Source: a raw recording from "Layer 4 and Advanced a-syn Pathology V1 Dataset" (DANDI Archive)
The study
Alpha-synuclein preformed fibrils, which seed Lewy-like aggregates, were injected into mouse primary visual cortex (V1), and neuronal calcium was imaged there in vivo months later. The collection covers layer 4 (Scnn1a-Cre:GCaMP8s mice, 3-6 months) and advanced pathology (Thy1-jRGECO1a mice, 11-13 months).

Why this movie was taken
It is one of many runs made to follow V1 activity. It shows live mouse 1965, 4 months after injection; the file does not say whether fibrils or control. The run is labelled DG, read as drifting gratings; stimulus times are not stored. Two-photon imaging of GCaMP8s, targeted mainly to layer 4 excitatory neurons; it brightens when they fire and does not label aggregates. Left: fluorescence. Right: rise above each pixel's 30th percentile in this clip, 0% (black) to +77% (white); fine speckle is noise, embossed edges are tissue motion. 150 frames, 0.4 s apart, 0-59.6 s, an excerpt (raw frames 356-955 of 1500, 10 Hz), 4 averaged per frame, so faster events are blurred. Frames rigidly aligned and smoothed; bleaching uncorrected. Contrast is specific to this movie. Scale not recorded; picture may be rotated or mirrored.

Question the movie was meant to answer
Which cells in this field, if any, change their calcium signal during the visual stimulation run, when, and how are any changes distributed across cells and time?

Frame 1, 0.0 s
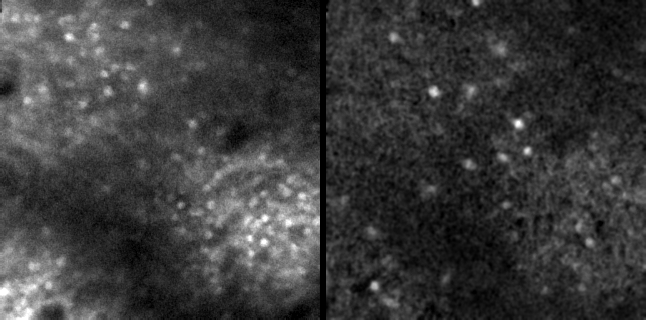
These are mainly layer 4 excitatory neurons in the visual cortex of a live mouse, seen as small round cell bodies within a diffuse glow, probably from their dendrites and axons plus out-of-focus cells. In V1 generally, layer 4 receives the main visual input from the thalamus. Its neurons combine that with strong local excitation and inhibition, and many fire best to particular grating orientations or directions. Spikes open voltage-gated calcium channels, and calcium binding brightens GCaMP8s, so each transient is a smoothed report of recent firing. The run probes which cells respond, and the wider study asks whether synuclein aggregates alter that activity; this animal's treatment is unknown.

At this moment activity is sparse and scattered. Roughly a dozen cells stand above their own low level, a few strongly, while most resolved cell bodies, including many bright ones in the densely labelled patches, are near theirs. Resting brightness therefore does not mark current firing; it also depends on expression and background. Several of the strongest rises lie in the dimmer tissue between patches, where less background glow may dilute the fractional change less. The dark gaps are probably vessels or their shadows. Because the excerpt starts mid-run, these cells could be responding to a grating or firing spontaneously; one frame cannot say.

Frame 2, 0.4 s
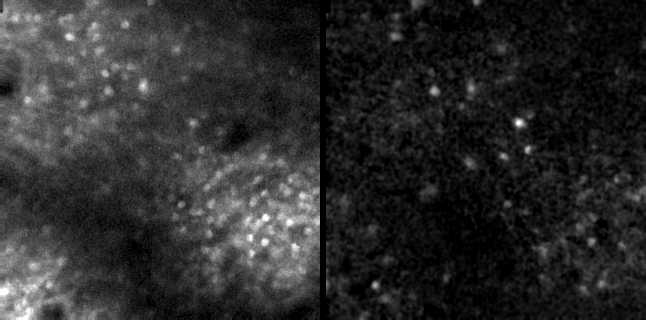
The active set is holding rather than being replaced. Nearly all the raised cells are the same ones as before, and most of what looks like a loss is shared with the tissue around them. The diffuse glow drops by about 7% of baseline within 0.4 s, while the cells stand out from their surroundings only slightly less than before. The strongest, in the dim tissue between the patches, even gains a little contrast. One in the upper-left patch gives up a small part of its own signal, as expected if it has slowed its firing and pumps and exchangers are clearing calcium. In mouse brain, GCaMP8s's half-decay time is about 200 ms [PMC10060165], so cells that barely change over 0.4 s have probably fired again or carry a large calcium load.

The fall in glow could be a shared decline in activity among many processes and out-of-focus neurons, but a small shift in focal depth would look similar. A few faint new rises in the dense lower-right patch are too close to flicker and motion to call firing. No coordinated onset appears, so nothing yet marks a grating response.

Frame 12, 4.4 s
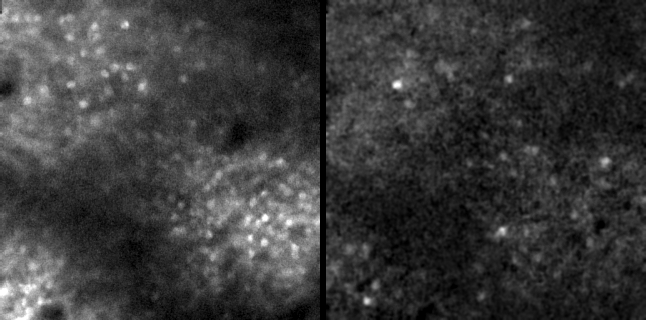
Over these four seconds the active set turns over: different layer 4 neurons fire in succession while the number active at once stays small. The strongest early cell, in the dim tissue near the dark gap, stays high to about 2.0 s, fades from 2.4 s and has about a quarter of its rise left by 3.2 s. That plateau far outlasts a single-spike transient, which in mouse brain halves in about 200 ms [PMC10060165], so it probably fired repeatedly before stopping. A lower-left cell, already raised, climbs to a peak at 2.0 s, then declines. Two upper-left neurons also hold plateaus, one from the start and one from about 1 s, and both fade after 2.8 s. Another neuron in the dim tissue peaks at 3.2 s and is already falling at 3.6 s, which suggests a brief burst. By 4.4 s the strongest signals are a new cell in the upper-left patch, which switched on at 4.0 s, and a second lower-left neuron, with others at the edges of the lower-right patch.

Such staggered timing could reflect differently tuned cells taking turns as gratings change, or spontaneous firing. The diffuse glow sinks to its floor at 0.8 s and again near 2.0 s, recovering unevenly, so shared input or focal shift both remain possible.

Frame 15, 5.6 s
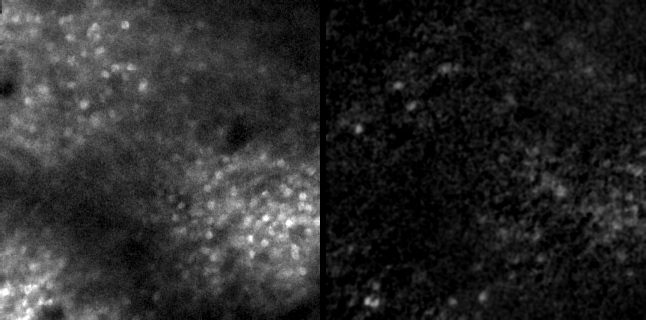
The handover between cells continues, and the active set thins. The upper-left neuron that led at 4.4 s dims at each step to a modest residue by 5.6 s, as expected if it has slowed its firing and calcium is being cleared; any stray spikes would stretch that decline. The two cells at the edges of the lower-right patch fade too, and are nearly gone by 5.6 s. Meanwhile a neuron nearer the left edge rises by 4.8 s and stays up to 5.6 s, so it has probably kept firing. The lower-left cells also remain raised.

The diffuse glow falls most sharply between 5.2 and 5.6 s, especially outside the lower-right patch, yet several cell bodies stay up, so they are not simply following the background. Less shared activity in processes could explain the drop, but cell outlines in the lower-right patch change as well, which favours some tissue movement. The faint rises there are therefore uncertain, and still no synchronous onset marks a grating.

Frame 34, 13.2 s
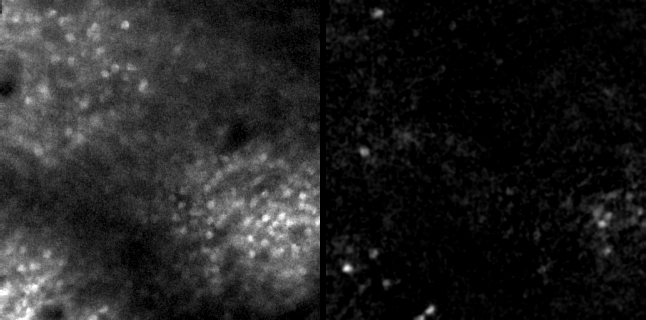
Firing shifts from a near-lull to a small group of neighbouring cells. From 6.0 to 6.8 s both the diffuse glow and nearly all the cell rises are close to their floor, though one lower-left neuron stays raised through the trough and strengthens again at 7.6 s before fading by 9.6 s. The glow is back by 8.0 s with few cells up. That reversal could be a shared pause in activity or a focal shift. By 9.6 s four other neurons in and beside the lower-left patch are raised together, and they stay up through 12.0 s while the glow around them fluctuates. This is the first clear co-active group, probably repeated firing driven by shared visual or local input, though without stimulus times a grating response is unproven.

By 13.2 s the group splits: two cells fade, the one at the bottom edge stays high, and the fourth strengthens to lead the field, so they are not simply moving together with focus. A neuron near the left edge, different from the earlier one there, is up from 12.0 s, and one at the right edge of the lower-right patch fires briefly, peaking at 11.6 s. A tight cluster in the lower-right patch brightens by 13.2 s, but cell outlines there also change, so its firing is less certain.

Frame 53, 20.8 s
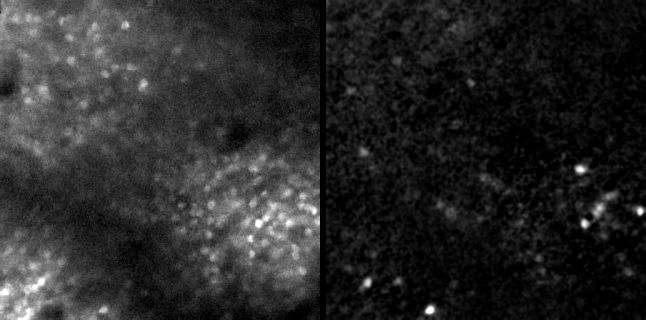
Firing moves from the lower-left group to the lower-right patch, where at least three layer 4 neurons come on almost together at the end. The lower-left neuron that was strongest at 13.2 s winds down slowly, to about 40% of its rise by 18.4 s. One near the upper-left edge weakens, fires again around 15.6 s and is fading by 18.4 s. A cell at the bottom edge stays high throughout, now for about 10 s. That far outlasts a single GCaMP8s transient, so it has probably kept firing.

The lower-right cluster also stays raised, with one member peaking at 15.6 s and a neighbour taking over by 18.0 s, although its streaked, changing outline, sharpest at 16.8 s, suggests that tissue movement contributes. The three compact rises at 20.8 s are more convincing: all are absent at 19.6 s, two have started by 20.0 s and the third by 20.4 s, and these cell bodies also brighten in the raw fluorescence while most neighbours do not. A lower-left neuron strengthens at the same time. Shared visual or recurrent input could recruit them together, making this the best candidate yet for a grating onset, though a spontaneous event would look the same.

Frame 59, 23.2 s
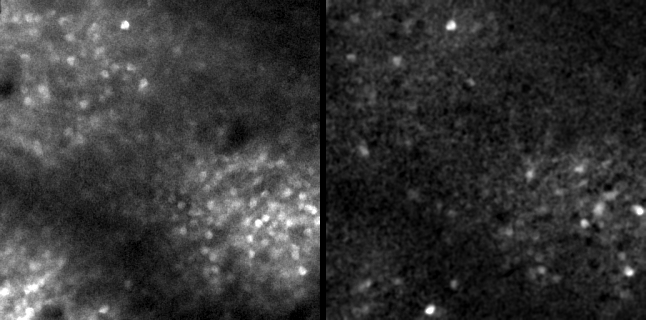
The three lower-right neurons that came on together now part ways, while new cells join one at a time. All three dim by 22.0 s. The upper one keeps declining, as expected if its firing has slowed, but the one at the right edge recovers by 22.4 s and is strong at 23.2 s, so it has probably fired again. The third recovers partly between 22.4 and 22.8 s, while the diffuse glow is still low, so that rise is probably its own. The lower-left cell that rose with them also fades. Their shared onset did not become shared sustained firing, which could reflect different tuning or adaptation, or a brief spontaneous event.

A neuron near the top of the upper-left patch switches on between 21.2 and 21.6 s, in raw fluorescence too, and stays up. Another, at the lower right, follows at 22.4 s. The bottom-edge cell remains high, now for more than 12 s, suggesting continued firing.

The diffuse glow bottoms out at 22.0 s and returns broadly only at 23.2 s. These staggered onsets look unlike one population-wide grating response.

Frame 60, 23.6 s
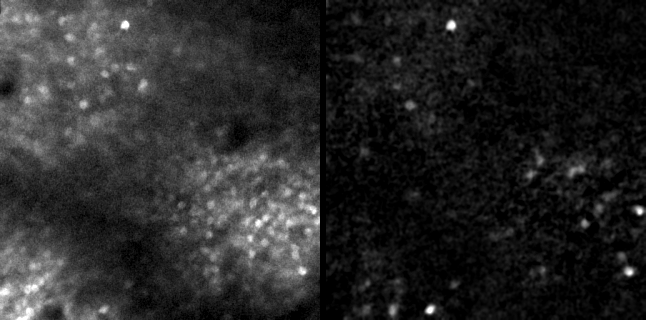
The strongest neurons keep their signal while the weaker rises and the diffuse glow collapse around them, which separates probable firing from shared background. The upper-left, right-edge, lower-right and bottom-edge cells do not dim as the glow falls across the whole field within 0.4 s; they stand out from their surroundings more than before. Their calcium rises are therefore local to those cells. In mouse brain, GCaMP8s's half-decay time is about 200 ms [PMC10060165], so cells that had stopped firing would usually show some loss over this step, and spikes probably continue to replace the calcium being pumped out.

Several modest rises in the upper-left patch and near the left edge shrink with the glow, so part of their signal at 23.2 s was probably out-of-focus or neuropil fluorescence. The glow's rapid return and loss could be a brief pulse of shared activity or a focal shift; reshaped outlines in the upper part of the lower-right patch favour some movement.

Against that fall, one upper-left neuron newly brightens, in raw fluorescence too, and a neuron near the bottom edge switches on from nothing within the same step. Recruitment remains piecemeal.

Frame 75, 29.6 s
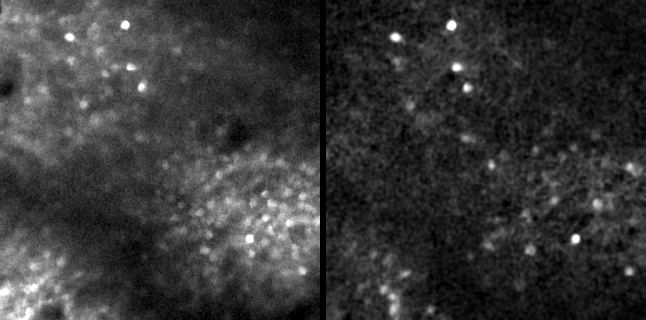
Firing collapses to a few persistent neurons, then spreads again by adding cells in sequence. The bottom-edge cell, high for about 14 s, fades by 24.8 to 25.6 s along with the right-edge cell, as expected if both slowed their firing. A neighbour near the bottom of the lower-left patch, on since 23.6 s, stays up through the whole interval. At 26.0 to 26.4 s the diffuse glow reaches its floor, yet that cell, the top upper-left neuron and the lower-right cell stay clearly raised, so their signal does not depend on background.

A second upper-left neuron appears briefly at 25.2 s, then builds from 26.4 to 27.6 s, which suggests accumulating spikes. At 28.0 s one lower-right neuron goes from almost nothing to among the strongest in the field within 0.4 s, and by 28.8 s several neighbours and a cell in the dim tissue are up, with a third upper-left neuron rising; a fourth joins by 29.6 s. The strongest recruits also brighten in raw fluorescence, whereas the weaker rises overlap the returning glow and are less certain.

The near-coincident activity at 28.0 to 29.6 s across two patches is another candidate for shared visual drive. The top upper-left neuron, however, has been up for about 8 s, and the older lower-right cell is declining, so the population is not following one time course.

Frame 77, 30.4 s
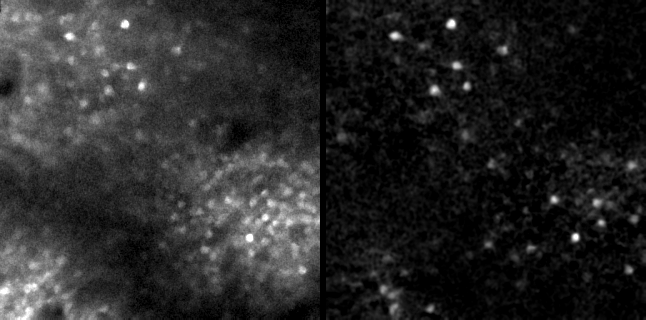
Recruitment continues as cells join in two small steps, giving one of the broadest co-active sets so far. By 30.0 s one neuron in the middle of the lower-right patch, moderately raised since 28.8 s, jumps to nearly double, which suggests a fresh burst. Two weaker cells come on between it and the right edge. By 30.4 s two more neurons are up, one within the upper-left patch and one in the dimmer tissue beside it. These two brighten in raw fluorescence while the diffuse glow falls across the field, so they have probably begun firing.

The strongest earlier recruits remain raised, although two of the upper-left cells are already dimming.

Since 28.0 s, onsets in two separate patches have spread over about 2.4 s, with the earlier cells still up. Shared visual drive would fit. In V1 generally, a drifting grating reaches different receptive fields at different phases, which can stagger firing; but at the 1.5 Hz drift used in one study of mouse V1 [PMC7092962] a cycle lasts under 0.7 s, so at a similar speed phase alone would not explain this spread. Spontaneous recruitment remains possible without stimulus times.

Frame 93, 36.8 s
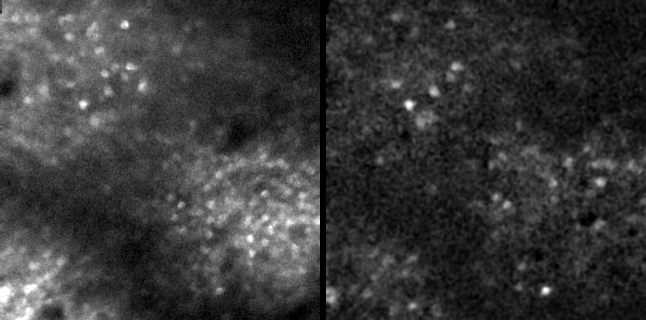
The broad set does not hold together: most of its neurons drop out at their own pace while others take over. The third upper-left recruit has lost most of its rise by 31.6 s, and the strongest lower-right cell by 32.4 s. By 31.6 s a pair at the upper margin of the lower-right patch, a cell at its left edge and a lower-left neuron are up, and another upper-left neuron joins by 32.4 s. The top upper-left neuron, strong since 21.6 s, begins to fade only after 33.6 s, so it has probably kept firing for about 12 s. At 34.4 to 34.8 s the diffuse glow reaches its deepest floor and every cell dims, but the margin pair, the left-edge cell and the upper-left cell recruited at 30.4 s still stand out. That last cell is strong again at 35.2 s and weakens from 36.0 s.

By 36.8 s another upper-left neuron and one low in the lower-right patch are strong. The upper-left recruit that faded early is weakly up again after about 6 s. Such a return could reflect a repeated preferred stimulus or another spontaneous bout. The margin pair fades gradually, with tissue movement making its exact end uncertain. This staggered turnover weakens the case for one shared grating response.

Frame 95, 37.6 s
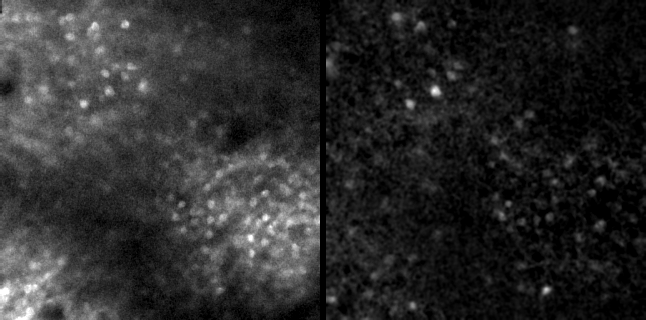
Within the upper-left patch, the lead passes between neighbouring neurons as the shared background falls away. The cell that was strongest at 36.8 s holds through 37.2 s, then loses about a third of its own rise by 37.6 s, as expected if it has slowed its firing. A neighbour, already moderately raised, strengthens by half over the same step, so it has probably fired again. Two neurons near the top of the patch also come up modestly, and a weaker rise appears in the dim tissue far from the dense patches. These oppose the fall in diffuse glow, so newly recruited firing is likely.

In the lower-right patch, broad rises give way to many small, faint, round ones while the cell bodies look sharper in raw fluorescence. A focal shift explains that better than many neurons starting to fire together. The strong cell low in that patch declines only slightly. Opposite changes in close neighbours again argue against one population-wide grating onset.

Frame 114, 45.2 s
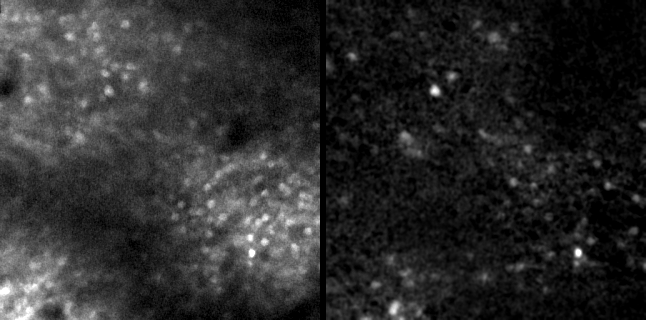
Firing narrows to a few sustained neurons, then returns abruptly in the lower-right patch. The upper-left neuron leading at 37.6 s stays strong to about 42.4 s, falls to a third of that by 43.2 s and is back to full strength by 44.8 s. That rebound fits slowed firing followed by a fresh burst. Its close neighbour is clearly up by 38.8 s, and the two largely rise and fall together, with shared peaks near 39.6 and 41.2 s, a shared low near 43.2 s and a shared, weaker rebound. The lows at 40.4 and 43.2 s fall in deep glow troughs, so focus may add to them, but the pair's signal does not follow the glow in general. They may share input. The cell that led at 36.8 s is nearly gone by 40.0 s.

The diffuse glow stays near its floor from 38.0 to 41.6 s, the longest trough so far, yet these cells remain raised, which argues that their firing continues without broad co-activation. At 42.0 to 42.4 s, as the glow briefly returns, two adjacent lower-right neurons and a third at the right edge switch on, the adjacent pair in raw fluorescence too, and the pair stays strong when the glow falls again at 42.8 s. One of the adjacent pair is down to about a third by 45.2 s while the other stays strong. Lower-left cells build from 44.0 s. Shared local or visual input could start this trio, but their different durations again suggest individual drive, tuning or adaptation.

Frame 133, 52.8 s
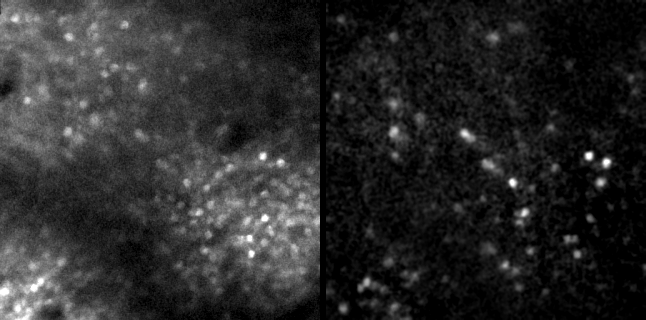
Firing turns over almost completely, and the lower-right patch builds one of the broadest co-active sets so far, in two steps. The leading upper-left neuron fades by 46.4 s and is little above its surroundings by 47.6 s. Two neurons nearer the right edge peak around 47.2 to 47.6 s, then drop out, and the strong lower-right cell holds to about 50 s before weakening. In the first step, at 47.6 to 48.0 s, an upper-margin neuron and one on the patch's left side switch on almost together, each near full strength within 0.8 s, with a weaker rise in the dim tissue. In the second, from about 50.4 to 52.4 s, two margin neighbours, more cells on the left side, a dim-tissue neuron and a lower-left one join, and one left-side cell is strongest only at 52.8 s.

The first two recruits stay raised in the glow trough at 48.8 s and hold for about 5 s, and two margin cells are bright in raw fluorescence at the end, so repeated firing is likely. By 52.8 s recruitment includes the dim tissue and upper-left patch, as the glow falls again.

Partial steps like these could come from shared visual or recurrent input reaching different subsets in turn, or from spontaneous firing; they do not resemble one sharp population response to a grating.

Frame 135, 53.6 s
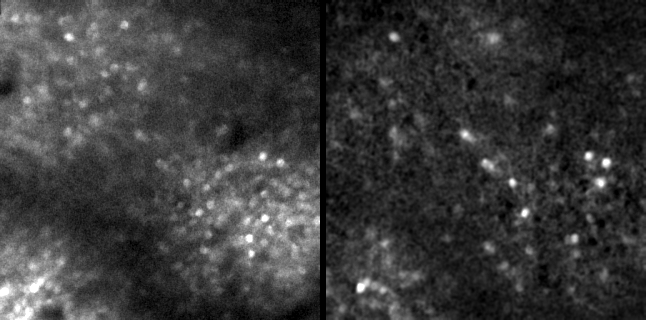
The co-active set mostly holds, with a few cells swapped in and out while the glow around them falls and returns. The three upper-margin neurons and the row along the left side of the lower-right patch stay raised through the glow dip at 53.2 s, so their signal is not simply background. The two brighter margin cells have been up for seconds, which suggests continued firing.

In the upper-left patch, one neuron near the top jumps from faint to strong at 53.2 s, in raw fluorescence too and against the falling glow, so it has probably just fired. It dims only slightly by 53.6 s. A lower neighbour fades to a diffuse residue, as expected if its firing slowed. A low cell in the lower-right patch also loses signal.

By 53.6 s a lower-left neuron strengthens, but glow and tissue there rise and reshape with it, so that gain is less certain. The broad glow return brings few new compact cells, so it does not mark a population-wide grating onset.

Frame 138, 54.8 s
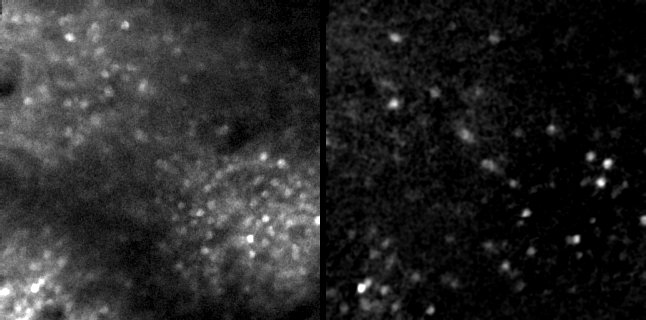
The broad co-active set thins along the left side of the lower-right patch, while other neurons join one at a time. Two cells in that row weaken over successive frames, as expected if firing slows and calcium clears. The upper-margin trio stays raised, so those neurons are probably still firing. Lower in the patch, a neuron strengthens by 54.0 s and largely holds. A right-edge cell appears by 54.4 s and grows, in raw fluorescence too. The bottom-edge cell that was high from about 11 to 25 s fires again, peaking at 54.4 s, so some neurons return after a long pause.

In the upper-left patch, the top neuron fades from its 53.2 s jump until 54.4 s, then picks up again at 54.8 s, which suggests another burst. A cell below it brightens by 54.4 s and strengthens by 54.8 s, opposing the background. The lower-left neuron stays strong after the glow falls, which makes firing a better explanation for its earlier gain.

The diffuse glow drops sharply at 54.8 s, mostly in the right half of the field. Regional loss of process activity or slight tissue tilt could do this; the new onsets remain too scattered to mark a grating.

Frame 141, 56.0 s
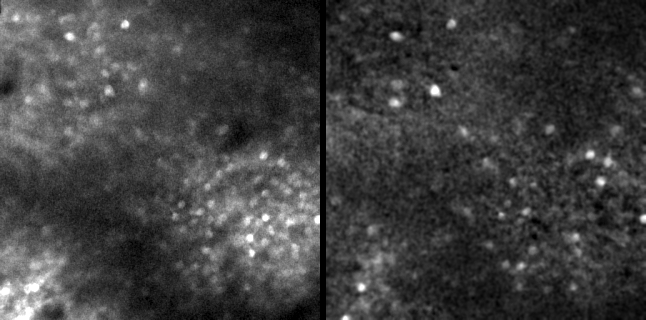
One neuron in the upper-left patch builds up step by step while several others wind down. It is faint at 54.8 s, then climbs through 55.2 and 55.6 s as the diffuse glow falls to its floor, and by 56.0 s it is the strongest signal in the field, in raw fluorescence too. Such a climb over about 1.2 s fits calcium accumulating from repeated spikes. Two neighbours in that patch stay raised throughout, so they probably keep firing.

The lower-left neuron and one low in the lower-right patch lose signal, as do two in the dim tissue between patches, consistent with slowed firing. The upper-margin trio and the right-edge cell persist through the trough.

The glow returns across the whole field at 56.0 s, with embossed edges in both upper-left and lower-right patches, so movement or focal shift probably contributes. The weaker rises appearing with it are uncertain, and only one cell shows a clear new build-up, not a population-wide grating onset.

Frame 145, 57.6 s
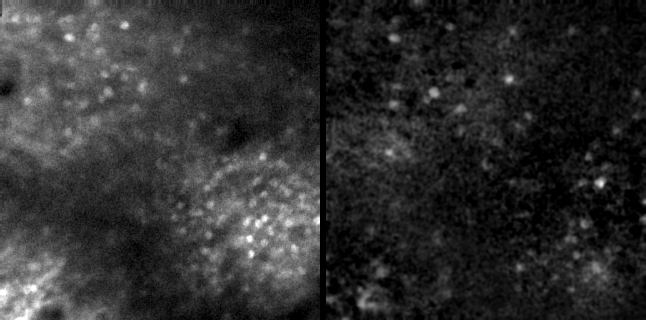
The broad co-active set is breaking up, leaving a few neurons raised while one new cell joins. In the upper-margin trio, two cells weaken from 56.4 s, one to a remnant and the other to almost nothing by 57.6 s, as expected if firing slows and calcium clears. The third dips at 56.8 s but is strong again at 57.6 s, so it has probably kept firing. The right-edge cell declines step by step from 56.4 s to about half. The upper-left neuron that had just built up stays strong to 57.2 s and weakens by 57.6 s.

At 57.6 s a neuron in the dim tissue beside the upper-left patch comes on sharply, in raw fluorescence too and against falling glow, so it has probably just fired. It is the same cell that fired a short burst at 3.2 s.

Tissue movement limits this reading: at 56.8 to 57.2 s, cell-sized dark spots cover the lower-right patch, the image border is displaced and the cells match their usual pattern worst in the clip, so some losses may be cells leaving focus. The lower-left rises blur similarly. Still, one trio member outlasts its neighbours, which suggests individual rather than shared offsets.

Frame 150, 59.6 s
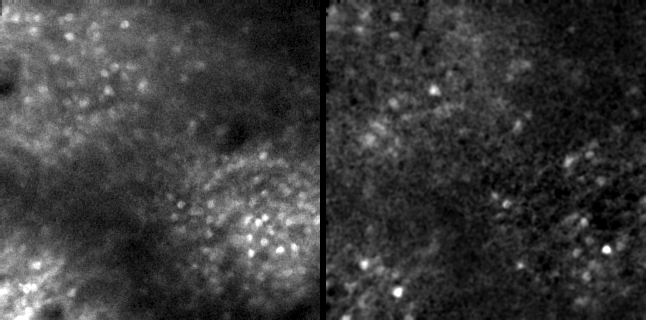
A tight group of layer 4 neurons in the lower-right patch fires nearly together, then separates. One cell low in the patch and another above it brighten by 58.0 s. By 58.4 s three neighbours switch on, in raw fluorescence too. Most of the group persists as the glow falls at 58.8 s, making firing more likely than background. The low cell has already weakened, and by 59.2 s one neuron clearly leads. It stays strong to the end, probably still spiking while its neighbours slow. Shared local or visual input could start such a cluster. Because it follows directly on the tissue movement, a change of focus may add to the shared onset, though different time courses within the group are harder to explain that way.

The remaining upper-margin cell declines, as does the dim-tissue neuron. At 59.6 s two lower-left neurons, new at 59.2 s, are strong, and the upper-left cell that had faded returns. Glow and reshaped edges return too, so the weaker rises are uncertain.

Across the clip, small local groups and staggered single cells dominate, with no population-wide onset; tuning to gratings cannot be tested without stimulus times.

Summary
Layer 4 excitatory neurons of V1 generally combine thalamic visual input with local excitation and inhibition. When they spike, calcium enters and GCaMP8s brightens; the signal falls as calcium is cleared. Here, a small and changing set of neurons was raised at any moment: of about 100 cell-sized sites that rose clearly at some point, about 11 were typically up together and about 25 at most. About a dozen were up at 0 s, and nearly all were near their floor by 6.8 s. A lower-left group was co-active from 9.6 to 12.0 s, and three lower-right neurons came on nearly together at 20.0–20.8 s. Broader sets assembled across two patches from 28.0 to about 31 s, and in two steps, at 47.6–48.0 s and 50.4–52.4 s, each losing members at different times. A last lower-right cluster rose at 58.0–58.4 s, leaving one clear leader. Some neurons stayed up for 8 to 14 s, probably by repeated firing, while others peaked briefly. The diffuse glow rose and fell throughout, from shared process activity, tissue movement or both.

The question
Partly answered. Many individual neurons changed their calcium signal. Compact rises that stand out from their surroundings and also show in raw fluorescence are the strongest evidence: 20.0–20.8 s (lower-right trio), 28.0–30.4 s (lower-right and upper-left cells), 42.0–42.4 s (adjacent lower-right pair), 47.6–48.0 s (upper-margin and left-side cells) and 58.0–58.4 s (lower-right cluster, with a focus caveat). Changes occurred in all three dense patches and the dimmer tissue between them, as staggered single cells and small local groups, without a clear population-wide onset. Onsets bunch slightly more than independently timed cells would, but with no detectable repeat, whereas in two other runs of this collection, one from the same mouse, they bunch about every 4 s. Stimulus-locked firing is thus possible but not shown in this excerpt. Tuning cannot be judged without stimulus times. Movement makes weak rises uncertain, notably at 56.8–57.6 s and 59.2 s. Effects of synuclein cannot be judged here.

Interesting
1. Some neurons return after silence. One upper-left cell is up at 0–2.8 s, again from 30.4 to about 46 s with dips, then from 54.8 s and once more at 59.6 s; the bottom-edge cell is up from 10.8 to 25 s and again at 54 s. They could be responding to a repeated preferred stimulus, or be excitable cells firing spontaneously. The recurrence is fairly certain, the cause is not, and so few bouts do not establish a rhythm. Test: align the full run to stimulus times and compare with grey-screen activity.

2. Some nearby neurons start together but stop separately (20.0–23.2 s, 42.0–45.2 s, 58.0–59.2 s). Shared input with individual adaptation or inhibition could do this. The timing is moderately sure, given the blur, but over the whole clip close cells were not clearly more alike than distant ones, so such clusters may be exceptions. Test: analyse the 10 Hz data after motion correction, compare with shuffled cell positions, and stimulate single cells optically.

3. Diffuse glow fluctuates while some cells stay high (26.4, 34.8, 48.8 s). It swings by about 16% either way, by a similar fraction in dense patches and dim tissue, and much the same in three other runs. It might follow arousal or locomotion through shared process activity, but focal shift is a strong alternative: in mouse V1, axial shifts of several microns are known to change signals during behaviour [PMC7318612]. Confidence in either is low. Test: add a calcium-insensitive marker, and record pupil and running.

